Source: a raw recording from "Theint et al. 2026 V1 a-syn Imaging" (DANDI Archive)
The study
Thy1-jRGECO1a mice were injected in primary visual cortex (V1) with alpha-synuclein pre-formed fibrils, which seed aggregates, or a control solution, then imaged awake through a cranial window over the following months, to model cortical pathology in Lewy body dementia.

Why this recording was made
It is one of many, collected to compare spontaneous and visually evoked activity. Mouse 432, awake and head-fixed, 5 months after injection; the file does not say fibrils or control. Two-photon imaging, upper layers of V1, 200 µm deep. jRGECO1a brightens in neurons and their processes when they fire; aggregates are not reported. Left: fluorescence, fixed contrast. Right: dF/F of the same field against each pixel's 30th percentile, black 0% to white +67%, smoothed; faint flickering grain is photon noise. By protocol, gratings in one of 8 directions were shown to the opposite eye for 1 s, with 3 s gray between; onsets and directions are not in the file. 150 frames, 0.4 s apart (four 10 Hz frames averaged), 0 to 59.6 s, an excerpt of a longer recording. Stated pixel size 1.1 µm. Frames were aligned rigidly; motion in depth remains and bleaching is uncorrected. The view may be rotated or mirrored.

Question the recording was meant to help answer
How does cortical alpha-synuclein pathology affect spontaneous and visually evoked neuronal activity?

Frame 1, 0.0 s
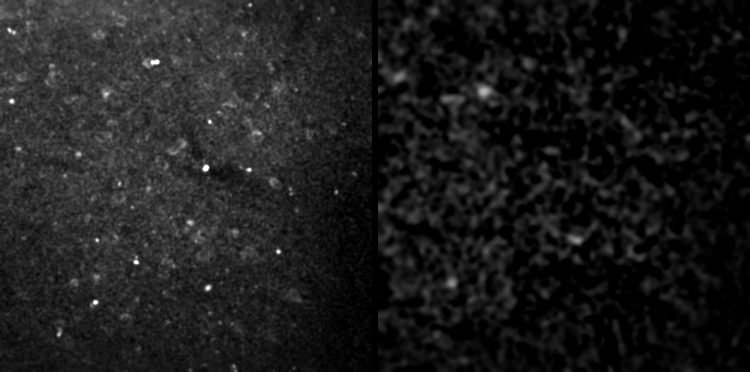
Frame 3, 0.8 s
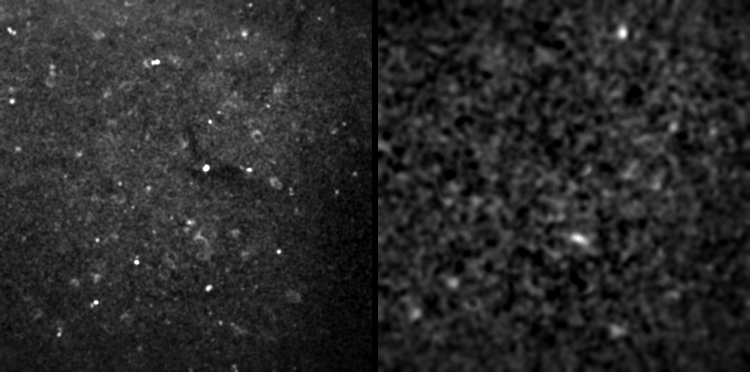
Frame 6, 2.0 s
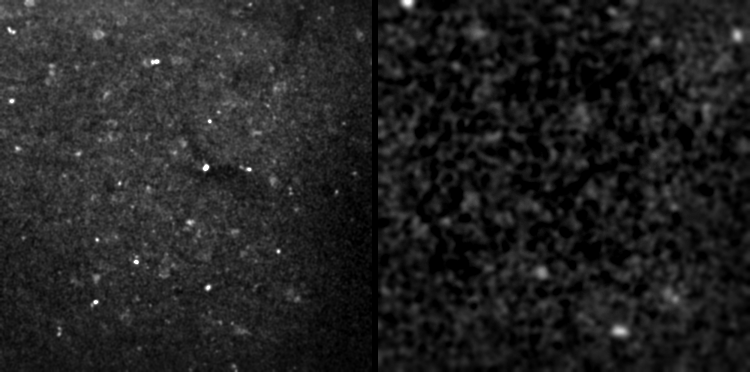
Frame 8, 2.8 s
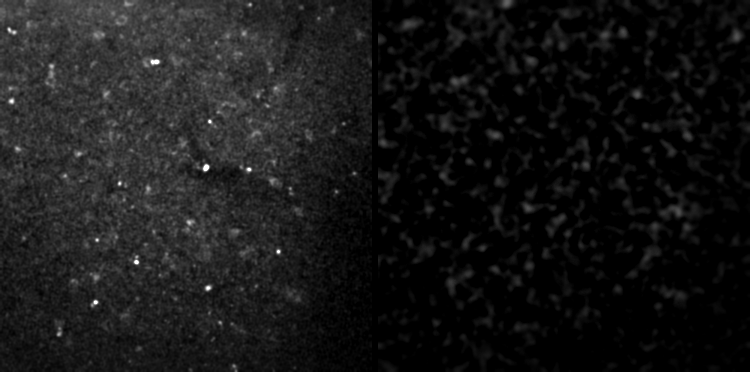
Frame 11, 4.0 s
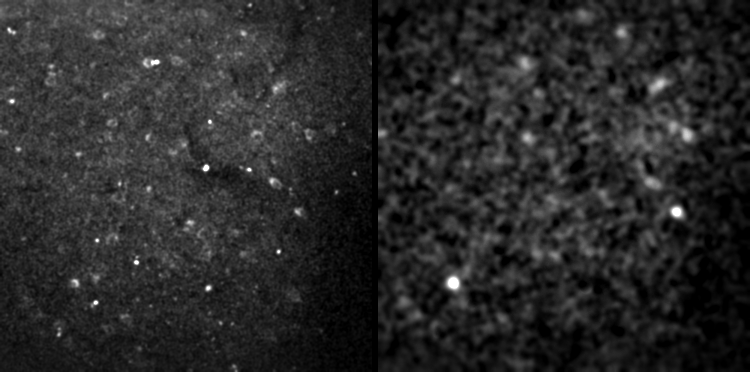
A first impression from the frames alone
Each activation lasts much longer than the 1 s grating and ends abruptly, so part of it is anticipatory, persistent or offset-driven. Seen: the haze and early cells leave the trough at about 3.2 s in the first cycle. The haze stays raised through 4.0-4.8 s, the late cells fire near 5.6-6.0 s, and the field is blank by 6.4-7.2 s. Later cycles look alike: some 2.5 s of raised activity, then a drop within one or two frames. Known: the protocol grating lasts 1 s and this indicator half-decays in under 0.2 s, so indicator lag cannot stretch 1 s to about 2.5 s. Inference: if the grating begins when the haze starts to rise, firing outlasts it by over a second, as an offset or reverberant response would. If it begins near the haze peak, the earlier ramp is release from suppression or learned anticipation of a perfectly regular stimulus. The fast collapse suggests active termination, such as inhibition. This matters for the study because the gray interval is then not a clean spontaneous period.

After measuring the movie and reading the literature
Long visual-cortex waves combine gray-screen activity and grating responses
Activity in this mouse's visual cortex stays raised for about 2.4 of every 4 seconds, and the evidence suggests that this joins gray-screen activity to the response to the moving stripes, with some sites going quiet as others take over, rather than one response outlasting the stripes.

No stimulus log exists for this clip and timing could not be varied, so cause remains inferred.

What is seen: field brightness in this awake mouse's V1 rises and falls every 4 s, staying above half-height for about 2.4 s (71% of variance locked to the cycle). The change scales with local brightness, and several bright puncta hardly change, so light leak and laser or focus cycling are unlikely. An earlier black-screen clip of the same mouse shows no lock. The abrupt ending is not confirmed: the fall takes about 2 s and is no steeper than the rise. Its look owes something to the dF/F panel's black floor.

The raised period is not one uniform activation. Without any subtraction, 25 of 150 sites fall and 45 of 150 rise between its early and late parts; with local neuropil removed, 40 fall and 27 rise. Signs held in odd cycles for nearly all sites chosen in even cycles. More than half of the sites switch neither way, and the falling group declines gradually. Switch-off recurs in mouse 641 (40 raw, 26 local) but not in 969 or at 73 um in this mouse.

The data give a partial substitute for the log. If eight directions repeat in fixed order, patterns driven by the grating should recur after eight cycles. In the late part, 5 of 7 such pairs stand out; in the early part, 0 of 7, despite equal or larger trial-to-trial variance. The late-versus-early contrast also appears in 641 (7 vs 1) and 969 (6 vs 0), and weakly at 73 um (2 vs 0). I infer that the grating begins near the one-frame peak at 0.8 s (present in 15 of 15 cycles) and ends near 1.8-2.0 s. On that reading the early haze is gray-screen activity recovering from a post-grating dip. This favours the reader's 'release from suppression' branch over persistent firing, at about 75%.

Against me: the early signal climbs in 13 of 14 cycles rather than being flat, so anticipation is not excluded; a post hoc lag set shows weak identity information early in the rise (p=0.0015); and a block-based version of the test is not clean in the spontaneous clip (p=0.0045). Pupil and movement were not measured.

The nearest paper I opened, PMC13496207, describes stimulus-inhibited cells rising through gray intervals as relaxation rather than prediction; PMC12094227 reports similar spiking. What is left is an instance in this dataset. The source preprint could not be opened.

Practical residue: in this recording, the gray interval is a dip followed by recovery, so a baseline taken there depends on where it is placed. The long raised period is not general, and nothing here bears on fibrils versus control.

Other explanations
1. Grating begins at the first rise (2.8-3.2 s) and firing outlasts it as reverberation or an offset response: about 10%. For: the 0.8 s peak (15 of 15 cycles) lies about 1 s after the half-rise; weak broad-lag signal at 3.2 s. Against: identity information would be absent during the grating (0 of 7 pairs) and strong only after it (5 of 7).
2. Anticipation of a regular stimulus, as a contributor: about 12%, not separable here. For: the early signal does ramp up in 13 of 14 cycles. Against: it does not resemble the coming grating pattern (r=0.04 to -0.07), and is nearly absent at 73 um in the same mouse; relaxation from the last stimulus gives the same ramp.
3. Actual grating of about 2-2.5 s: under 5%. Against: identity window about 1.2 s in three recordings, FWHM 0.92 s at 73 um.
4. Light leak, laser or focus cycling: under 3%. Stimulus-locked pupil change or body movement was not measured and could add to the field-wide dip.
5. Active inhibitory termination: untested; the fall is no faster than the rise, so abruptness is not evidence for it.

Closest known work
Nearest opened: PMC13496207 (passages). Two-photon imaging in awake mice, areas PM and VISa, repeated stimuli with gray intervals. Same: stimulus-activated and stimulus-inhibited classes, the latter rising before the next stimulus; shown there to be relaxation, not prediction. Differs: 0.2 s audiovisual static grating, GCaMP8f, jittered intervals. Left as new: only the instance in V1 with 1 s drifting gratings in this dataset, and the timing of identity information without a log.
PMC12094227 (passages): spiking. STIM-OFF clusters suppressed by images and active in gray intervals; visual areas ramp from the previous offset with no response timed to the omission. Differs: 250 ms natural images, trained mice, electrophysiology.
PMC10849505 (not opened; abstract): V1 layer 2/3 activity rises at the time of an omitted stimulus after multi-day training; supports the anticipation rival.
PMC6181368 (passages): Thy1-jRGECO1a half-decay 110-180 ms, supporting the reader's kinetics premise.
PMC4537103 (opened but only the header returned; abstract): rebound depolarization after flashes in awake V1; bears on the offset rival.

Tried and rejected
Additive light leak: rejected by brightness scaling. Laser or focus cycling: disfavoured by puncta that barely change. My own 47/48 site count: replaced, because median subtraction can manufacture opposed groups (redone). My description of the early phase as a flat plateau: withdrawn. Reading grating phase from the clip's raw-frame number: unreliable, tuned windows fall at different session phases in different recordings. Lag set 3/5/8/11/13: chosen after seeing the main movie; lag 8 alone follows from eight directions. Whole-cycle lag test: found nothing. Template correlations within +/-0.4 s are circular and unused; those at +/-0.8 s (r=0.11) adjoin the template.
Processing of the raw data: averaging four frames to 0.4 s can blur onsets and lengthen events by up to about one frame, but cannot turn 1 s into 2.4 s, and the 73 um movie, processed the same way, gives 0.92 s. The right panel's 30th-percentile baseline and black floor at 0% make troughs look blank and the ending sharper than in fluorescence; I measured the left panel. The 60 s excerpt holds only 15 cycles and 7 eight-cycle pairs. It is a single plane, so depth motion cannot be fully excluded.

